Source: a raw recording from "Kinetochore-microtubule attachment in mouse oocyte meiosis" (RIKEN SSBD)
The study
The authors ask how the stability of attachments between kinetochores and spindle microtubules is regulated in space and time during meiosis I in mouse oocytes, looking at Aurora B/C kinase and the phosphatase PP2A.

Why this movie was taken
It is one of several raw recordings of oocytes expressing a PP2A regulatory subunit, B56 or B55, so that the two can be compared. According to the folder name this one is B56, fused to three mEGFPs. No drug or other treatment is recorded. Left panel: confocal fluorescence, maximum projection of 17 planes 1.5 µm apart, green for the fusion and magenta for H2B-mCherry (chromosomes). Right panel: transmitted light, middle plane only. 66 frames about 15 min apart, 0 to 975.9 min; 0.068 µm per pixel, field 30 µm, so only part of the oocyte may be in view. The stage at the first frame is not recorded. Two frames are missing and black. Jumps of the whole field are probably microscope re-centring. The images are smoothed, with gamma 0.8 and one fixed contrast per channel, so a weak channel can show mostly background; bleaching is uncorrected. The projection removes depth.

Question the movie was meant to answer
Where is the B56 fusion relative to the chromosomes, and does its distribution change over time?

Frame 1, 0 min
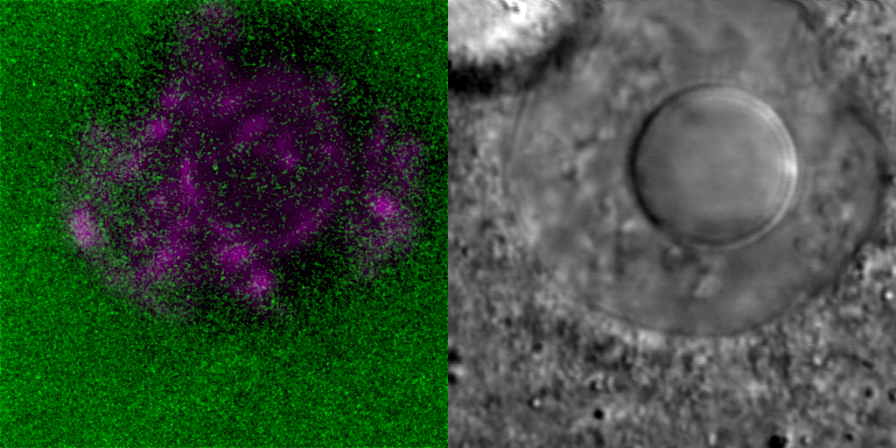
This mouse oocyte is still arrested in prophase I, its germinal vesicle (the large oocyte nucleus) intact: in transmitted light a smooth nuclear boundary encloses clear nucleoplasm and one round, compact nucleolus about 11 µm across. H2B-mCherry shows chromatin that has not yet condensed into separate bivalents (paired homologous chromosomes). It lies in diffuse patches, some of them bright, through the nucleus and partly along the nucleolar surface.

The B56 fusion is mostly cytoplasmic, since its signal fills the surroundings and drops sharply within the nucleus. The intact envelope therefore appears to keep most of this PP2A subunit away from the chromosomes; the sparse grains over the nucleus are probably noise or cytoplasm above and below it in the projection.

In oocytes generally, Cdk1 activation breaks down the envelope, chromosomes condense, and a spindle assembles without centrioles. Over hours, kinetochores make and correct microtubule attachments before homologues separate and a polar body is extruded. Aurora B/C phosphorylation destabilises attachments, while B56 can bring PP2A to kinetochores through BubR1 and to centromeres through shugoshin, opposing that phosphorylation. The experiment asks whether B56 collects on chromosomes once it gains access, and whether that pool changes as meiosis I proceeds.

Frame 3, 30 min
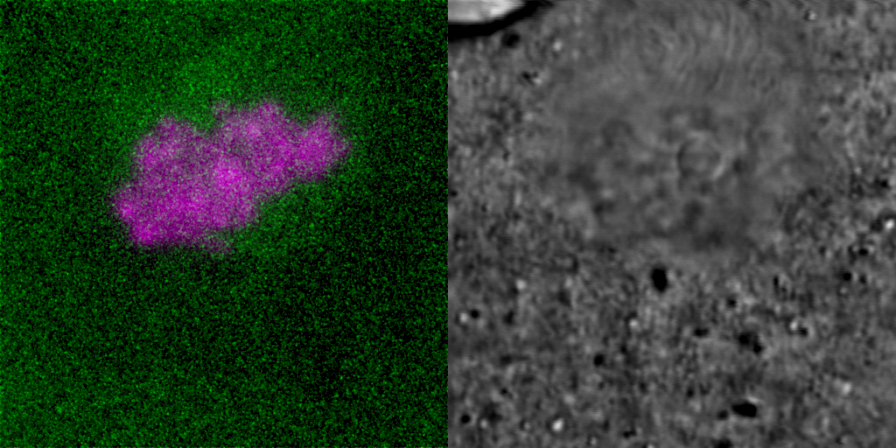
The oocyte has resumed meiosis: its germinal vesicle broke down between 15 and 30 min. At 15 min the nucleus still excluded B56 and held its large nucleolus, while H2B-marked chromatin looked somewhat more clumped. By 30 min the nuclear boundary and compact nucleolus have gone, leaving a smoother, granule-poor zone with a faint ring about 3 µm wide, possibly a nucleolar remnant. Cdk1 activation probably drove both the envelope and nucleolar disassembly.

The chromosomes have condensed and gathered into one irregular mass about 16 by 9 µm, too crowded in projection to resolve bivalents. Early microtubules probably help collect them, with actin another possible contributor, but neither is labelled.

B56 now surrounds the chromosomes and is enriched in the zone around them, yet it is about a fifth dimmer over the condensed mass itself and forms no kinetochore or centromere foci. This shows access, not recruitment. Its cytoplasmic signal had already dimmed by 15 min, before breakdown, so entry into the nucleus cannot explain that loss; bleaching or a focus change may.

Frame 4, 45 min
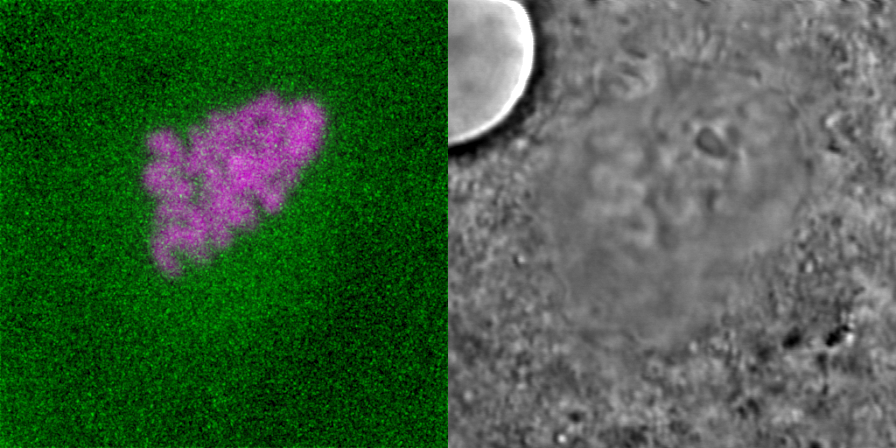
The condensed chromosomes are now distinguishable along the edge of their cluster. H2B-mCherry shows short, thick lobes and a notched outline where the mass was blurred at 30 min, and curved, rod-like bodies in transmitted light match it in position. The cluster is narrower, about 15 by 8 µm, so bivalents are probably still condensing and being drawn together, although tilting in the projection could also narrow it. No metaphase plate has formed, which fits early prometaphase.

The former nuclear region remains a smooth zone largely free of granules. The faint ring is gone and a dark oval body about 2 µm long lies among the chromosomes, so the possible nucleolar remnant remains uncertain.

B56 stays diffuse, slightly higher beside the chromosomes, roughly within the smooth zone. Exclusion of organelles leaves more room for soluble protein there, which could explain this without specific binding; there are still no centromere-like foci.

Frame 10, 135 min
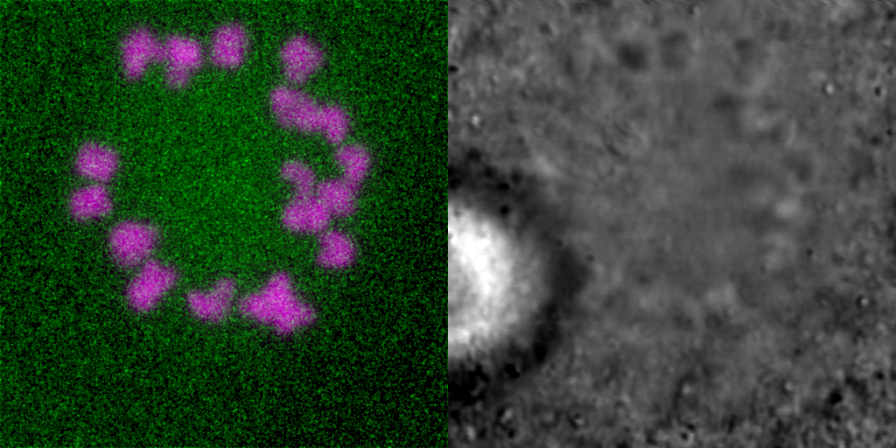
The oocyte has moved through early prometaphase, turning its single chromosome cluster into a near-complete ring about 20 µm across. After tightening into a band by 60 min, the H2B-marked chromosomes stretched into an arc by 75 min and separated quickly by 90 min. Outward movement then slowed as the ring filled in by 135 min. Most bodies now look like single, compact bivalents, though some still overlap.

The nearly empty centre fits a belt seen down its axis better than chromosomes scattered over a sphere, which would also project centrally. In mouse oocytes generally, a growing microtubule ball pushes bivalents onto its surface, where they form a prometaphase belt before stable end-on attachment. That is probably happening here, with the unlabelled spindle inside.

B56 remains diffuse and slightly higher inside the ring, consistent with organelle exclusion or weak spindle association, without clear centromere foci.

A thin outline around the smooth zone at 60 min suggests envelope remnants outlasted the barrier I described as gone.

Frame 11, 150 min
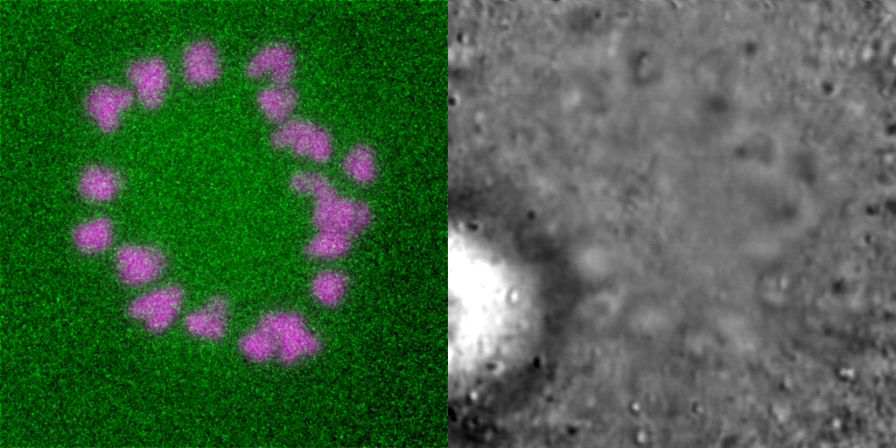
The oocyte keeps its bivalents in the prometaphase belt and spaces them more evenly around it. H2B-marked bodies shift only a few micrometres relative to one another, and the ring stays about 20 µm across, so the fast outward phase is over. The gap in the ring narrows, while one bivalent on the opposite side now stands apart from its neighbours; a tight group beside it and another further along the ring remain unresolved. This probably reflects lateral sliding along microtubules and mutual repulsion of chromosome arms, though tilt of the belt could contribute. The still-empty centre means that biorientation into a plate is not yet under way, at least in this view.

B56 brightens by about half inside the ring and roughly doubles in the cytoplasm, so its relative enrichment inside falls. A rise this widespread does not indicate recruitment; focus or continued expression could explain it. The bivalents carry no B56 foci and stay slightly dimmer than the signal between them.

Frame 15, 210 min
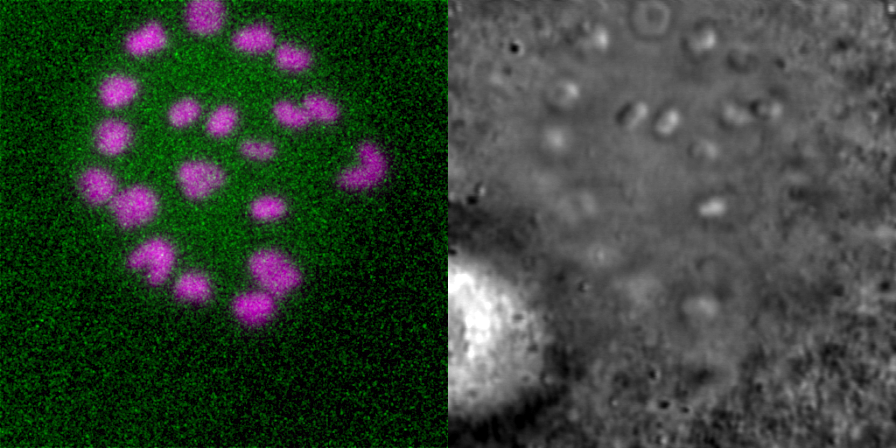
The oocyte is breaking up the open side of its prometaphase belt as bivalents move into the formerly empty centre. One is inside by 165 min and central by 180 min, when the rest still form a round ring. More turn inward from the right side between 180 and 195 min, while the left arc stays nearly in place. Simple tilting would not be so one-sided, and transmitted light shows several inner bivalents sharp in its middle plane, so many probably lie inside the microtubule mass. Motors may be pulling them in as kinetochores gain end-on attachments, but no plate has formed.

One inner body lengthens by 195 min and appears as two, about 2.5 µm apart, by 210 min; this could be a stretched bivalent, separated homologues or two neighbours parting.

B56 dims, most strongly in the cytoplasm by 210 min, leaving the spindle region relatively higher. Weak spindle retention could explain that, but so could uneven focus; no centromere foci appear.

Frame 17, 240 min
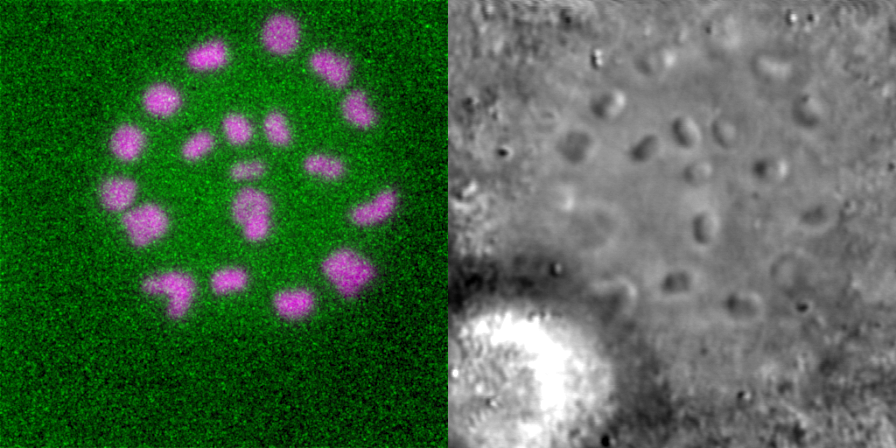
The oocyte is gathering its bivalents into a flatter array, a round outer belt about 18 µm across with seven bodies inside. The belt has closed again: the bivalent that stood outside has joined its contour, and two at its lower edge have spread apart. More outer and inner bivalents are now sharp together in the single transmitted-light plane, so they probably share a disc seen roughly end-on. An early plate would look like this, so my "no plate has formed" at 210 min was too firm.

Inside, one touching pair separates to about 4 µm while two other bodies converge until they overlap, probably as motors and changing attachments reposition them. I count about 20 bodies, matching the mouse's 20 bivalents; the pair noted at 210 min stays 2.5-3 µm apart and is therefore more likely neighbours than separated homologues.

B56 brightens everywhere, reversing the earlier dimming, which was probably focus or imaging. It remains higher in the spindle region, without centromere foci.

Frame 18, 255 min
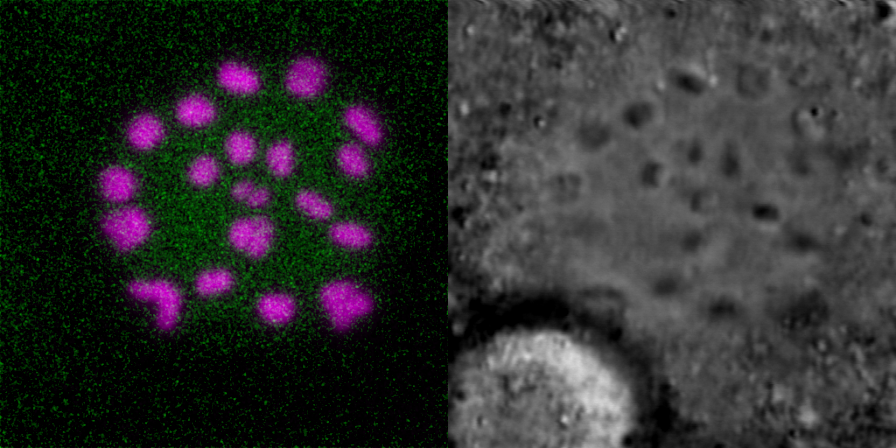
The oocyte draws its bivalents into a more compact array, still a closed outer belt with the same inner set. The belt shortens from about 18 to 15.5 µm along its longer axis but only slightly across. Most outer bivalents also shift clockwise by roughly 10°, unevenly, while the inner ones turn less. Probably the spindle is rolling or tilting as kinetochore forces gather the plate; tilt alone could produce much of the flattening. One faint inner body now shows two lobes about 1 µm apart, perhaps a bivalent turning side-on, and the overlapping pair beside it rounds up. Nothing indicates homologue separation.

B56 dims again, especially in the cytoplasm, leaving the spindle region clearly outlined. H2B-mCherry stays bright, so my earlier focus explanation for these swings is less convincing; variation in mEGFP imaging fits better. A fixed display cutoff may exaggerate the contrast, but B56 remains relatively spindle-enriched, without centromere foci.

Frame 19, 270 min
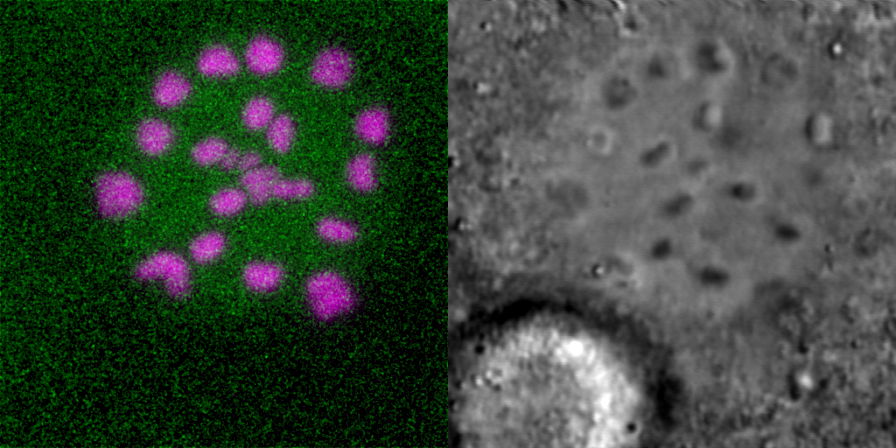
The oocyte keeps rearranging its bivalents within the early plate rather than drawing them closer together. The outer belt stays about 16-17 µm across, so some of the compaction I described at 255 min was probably tilt. The array turns about another 10° clockwise and shifts about 1.5 µm away from the large round body beside it, which stays put. The spindle itself is therefore probably rotating and drifting, as stage movement would have carried both.

The inner bivalents do not follow this as a rigid set. The overlapping pair separates by about 2.5 µm, while others close up into a touching chain across the centre. The faint body and one neighbour each show two lobes about 1.2 µm apart, probably bivalents lying partly side-on, perhaps under kinetochore tension. Nothing shows homologues separating.

B56 brightens again, mainly in the spindle region, recovering part of the dip at 255 min and pointing to fluctuation rather than recruitment. It still forms no centromere foci.

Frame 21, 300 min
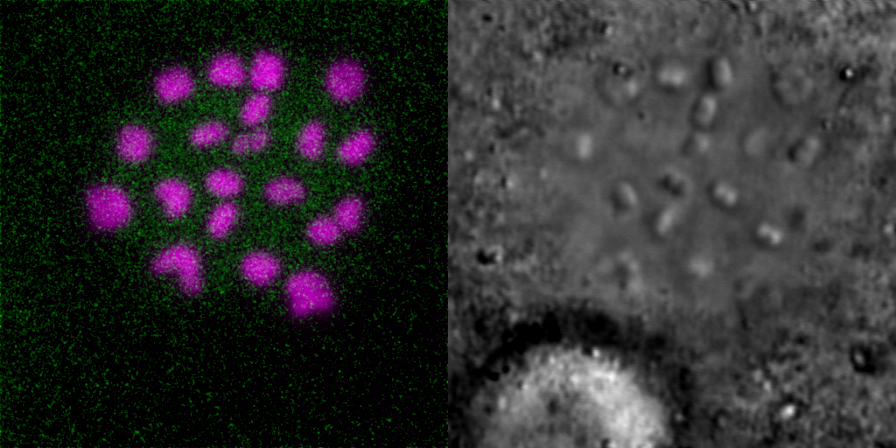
The oocyte is spreading its inner bivalents more evenly across the early plate while the plate stays about 15-17 µm across. The touching chain across the centre has come apart by 285 min. Two bodies then merged beside it part to about 3.5 µm by 300 min, as one bivalent leaves the outer belt and moves inward. The belt no longer turns in one direction. The bivalents therefore probably move individually through kinetochore pulling and crowding between arms, while I still count about 20 throughout.

The faint two-lobed body stretches from about 1.3 to 2 µm by 285 min, then returns to about 1.3 µm. Homologues that had separated would be unlikely to rejoin, so this fits a linked bivalent stretched and relaxed by changing attachments, though tilting could mimic it.

B56 brightens further at 285 min, then falls by more than half at 300 min in both spindle region and cytoplasm, while H2B-mCherry stays bright, again suggesting fluctuation. Centromere foci remain absent.

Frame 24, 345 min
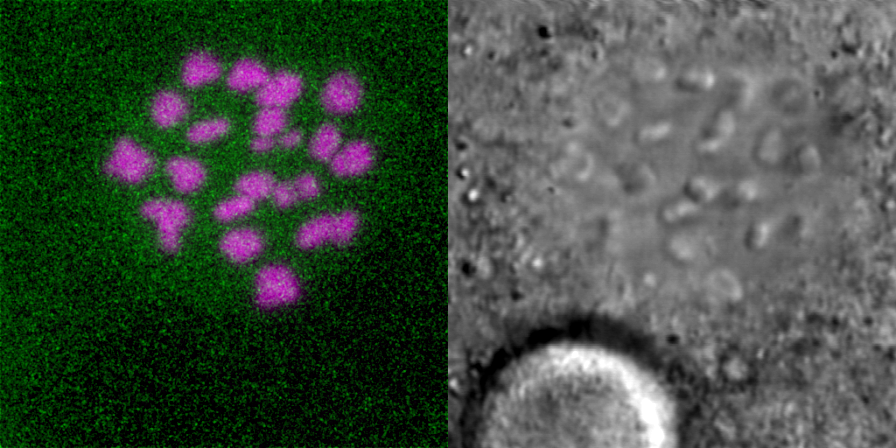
The oocyte is probably increasing tension on its bivalents within the early plate. The faint two-lobed body stretches from about 1.3 to 2.2 µm by 315 min, with no H2B signal visible between its lobes, then shortens to about 1.8 µm by 345 min. A second inner bivalent, a single oval at 300 min, opens into two lobes now about 1.8 µm apart. Partial recoil supports a surviving link in the first, but separated homologues cannot be excluded. Several elongated bivalents now share one oblique direction, as expected if kinetochores are biorienting along a common spindle axis slightly tilted to the view.

The outer belt shifts roughly 10° clockwise, unevenly, and narrows slightly to about 15 µm, perhaps through rolling or tilt of the spindle.

B56 brightens at 315 min and again by 345 min in both spindle region and cytoplasm. The cytoplasm gains more in proportion, so the spindle enrichment is less marked, and B56 still forms no centromere foci, even on the stretched bivalents.

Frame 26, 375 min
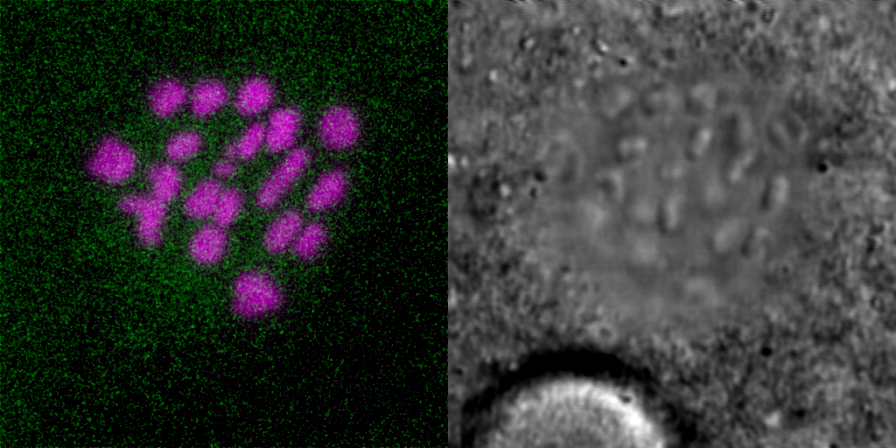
The oocyte is probably bringing more bivalents under opposing kinetochore pull. By 360 min nearly all the elongated inner bivalents, and several outer ones, point along the same oblique direction, and most still do at 375 min. This strengthens the idea of a shared spindle axis tilted to the view. The two split bivalents shorten slightly, to about 1.5 µm between lobes at 360 min, so stretching is not running on into separation. One of them then lines up end to end with a neighbour to form a rod about 4 µm long, more likely two overlapping bivalents than one greatly stretched.

The plate stays loose. Part of its outer belt flattens into a row, while one bivalent on the opposite edge lags about 1 µm further from its neighbours.

B56 dims at 375 min, by about a third in the spindle region and nearly half in the cytoplasm, so its relative enrichment in the spindle region rises. That signal extends beyond the bivalents on one side, perhaps toward one spindle half, but centromere foci remain absent.

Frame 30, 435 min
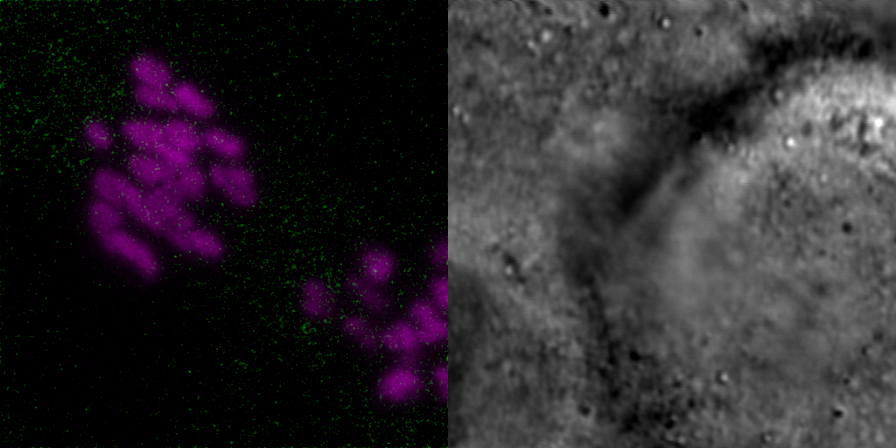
The oocyte enters anaphase I, dividing its homologues into two sets. Up to 390 min the bivalents keep their plate and oblique alignment. By 405 min many long axes have swung to a new direction, probably because the spindle turned. By 420 min the chromosomes still form one group but crowd into overlapping elongated bodies, and an elongated, granule-poor zone along the new axis suggests the spindle lies less end-on. At 435 min two H2B-marked groups sit at least 18 µm apart, the second partly out of view, with a curved boundary between them.

Separase cleavage of arm cohesin and spindle elongation would explain so fast a split, between 420 and 435 min and about 6.5-7 h after envelope breakdown. The boundary probably marks the forming polar body. The view jumps, but the large smooth sphere beside the spindle stays in the field, so this is most likely the same oocyte. Companion oocytes of the series also divide their chromosomes at 405-465 min.

B56 falls almost to background everywhere while H2B-mCherry also dims, so depth or imaging may contribute. Neither set shows clear B56 enrichment, but weak recruitment could not be detected.

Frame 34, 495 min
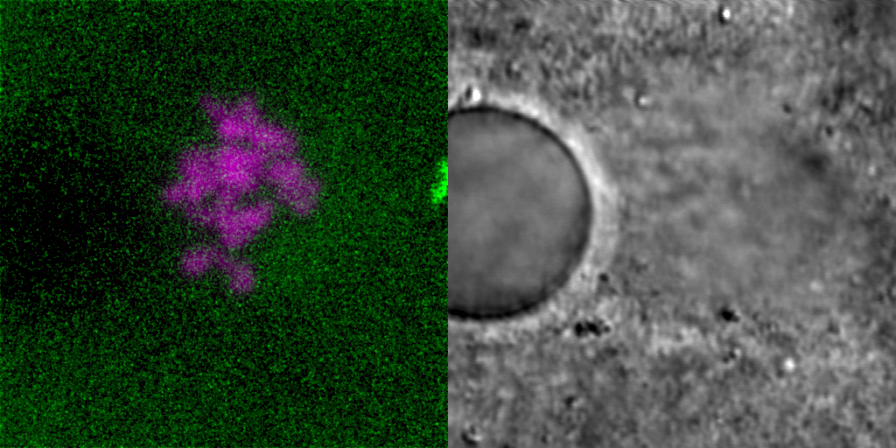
The oocyte completes anaphase I and moves into early meiosis II with half of its chromosomes. The kept set carries a little under half the H2B signal present before the split, as expected when one homologue of each pair leaves. Its chromosomes, elongated and parallel at 435 min, draw into a compact mass of about 8 by 9 µm by 465 min, then loosen into an irregular cluster about 13 µm long by 495 min. In other mouse oocytes chromosomes are most tightly gathered at interkinesis, 40-80 min after anaphase onset, before prometaphase II separates them (PMC6680117). No nucleus re-forms.

The partner set stays largely out of view, with only an edge visible at 480 min, so polar-body extrusion is inferred. The large, smooth sphere beside the chromosomes excludes B56 and may be injected oil.

B56 partly recovers by 495 min, chiefly in cytoplasm and the granule-poor zone, without chromosome foci; a depth shift may contribute, as the sphere comes into sharp focus. A bright B56 patch about 3 µm long appears toward the partner set, cut by the field edge. It is probably the midbody left by the division, as similar crescents or rings follow anaphase in two companion B56 oocytes; autofluorescence is not excluded.

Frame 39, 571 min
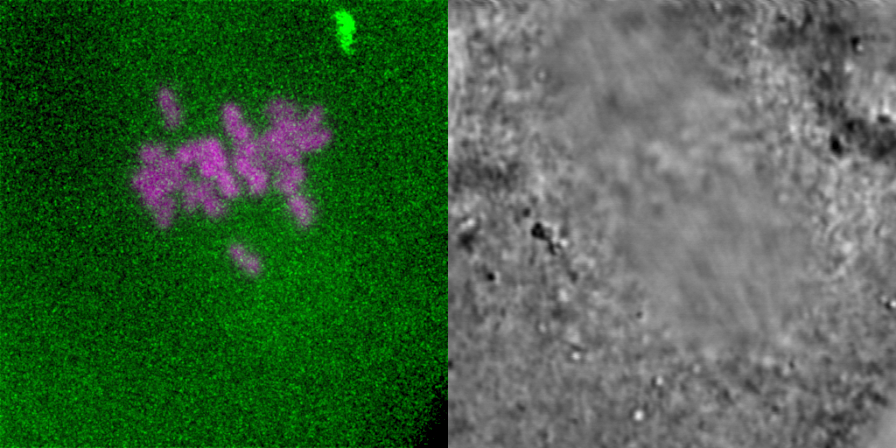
The oocyte assembles its second meiotic spindle and brings most of its chromosomes to that spindle's equator. The compact cluster first loosens, then by 525-540 min scatters H2B-marked chromosomes across more than 20 µm, with several strays toward both ends of an elongating, granule-poor zone. By 556 min nearly all have drawn back into a band about 14 µm long, which persists at 571 min with one stray chromosome on each side. Fine striations running across the band, probably microtubule bundles, show in transmitted light on both sides of it. Chromosomes probably moved toward the poles, then congressed through motors and opposing kinetochore pulls. Other mouse oocytes behave this way in prometaphase II: chromosomes move poleward, a few up to 15 µm from the centre, and congress within about 70 min, without a belt (PMC6680117).

B56 dims during scattering and brightens broadly by 571 min, staying slightly higher over one spindle half. It forms no centromere foci, so the rise again looks like fluctuation. The bright patch, about 2.5 by 4 µm, stays on the presumed polar-body side and off the chromosomes. A midbody remnant would persist there: its marker MKLP1 stays between egg and polar body while the metaphase II spindle forms (PMC10654508).

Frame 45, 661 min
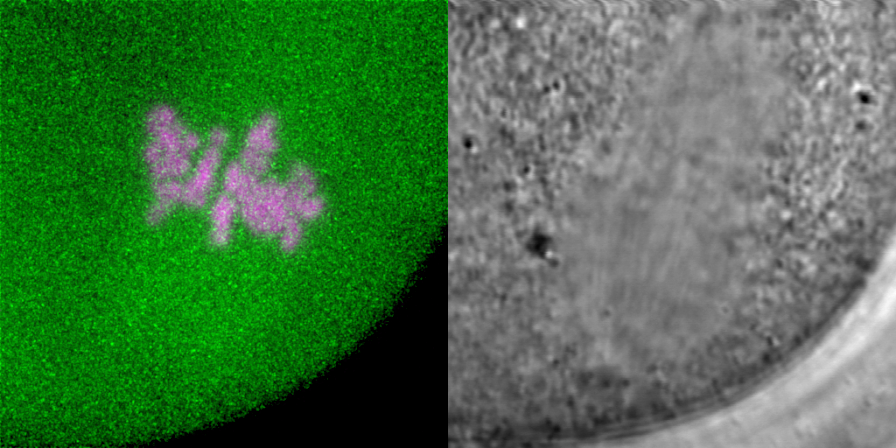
The oocyte is in metaphase II or late prometaphase II, with its spindle settling nearer the visible cortex. The chromosome band goes from roughly 21 to 15 µm from the plasma membrane by 601 min, then stays at about 13-14 µm. The microtubule-like striations swing clockwise by some 30-40°, so the spindle turns as it approaches. In mouse eggs generally, actin holds the metaphase II spindle near the cortex; oocyte rolling could also account for both movements here.

The H2B-marked bodies, many about 3 µm long, lie parallel to the striations. Companion oocytes show the same elongated, parallel chromosomes on the plate they form after anaphase I, so this shape fits pairs of sister chromatids on a second spindle and does not require bivalents.

Both strays rejoin the plate by 601 min, but one chromosome lies about 3 µm clear of it at 616 min and another beside its edge at 646 min, before the plate closes up by 661 min. Alignment is thus reversible, perhaps as attachments are corrected.

B56 falls at 601 min and is brightest throughout at 661 min, slightly higher in the cortex-facing spindle half, still without centromere foci. The bright patch is no longer in view.

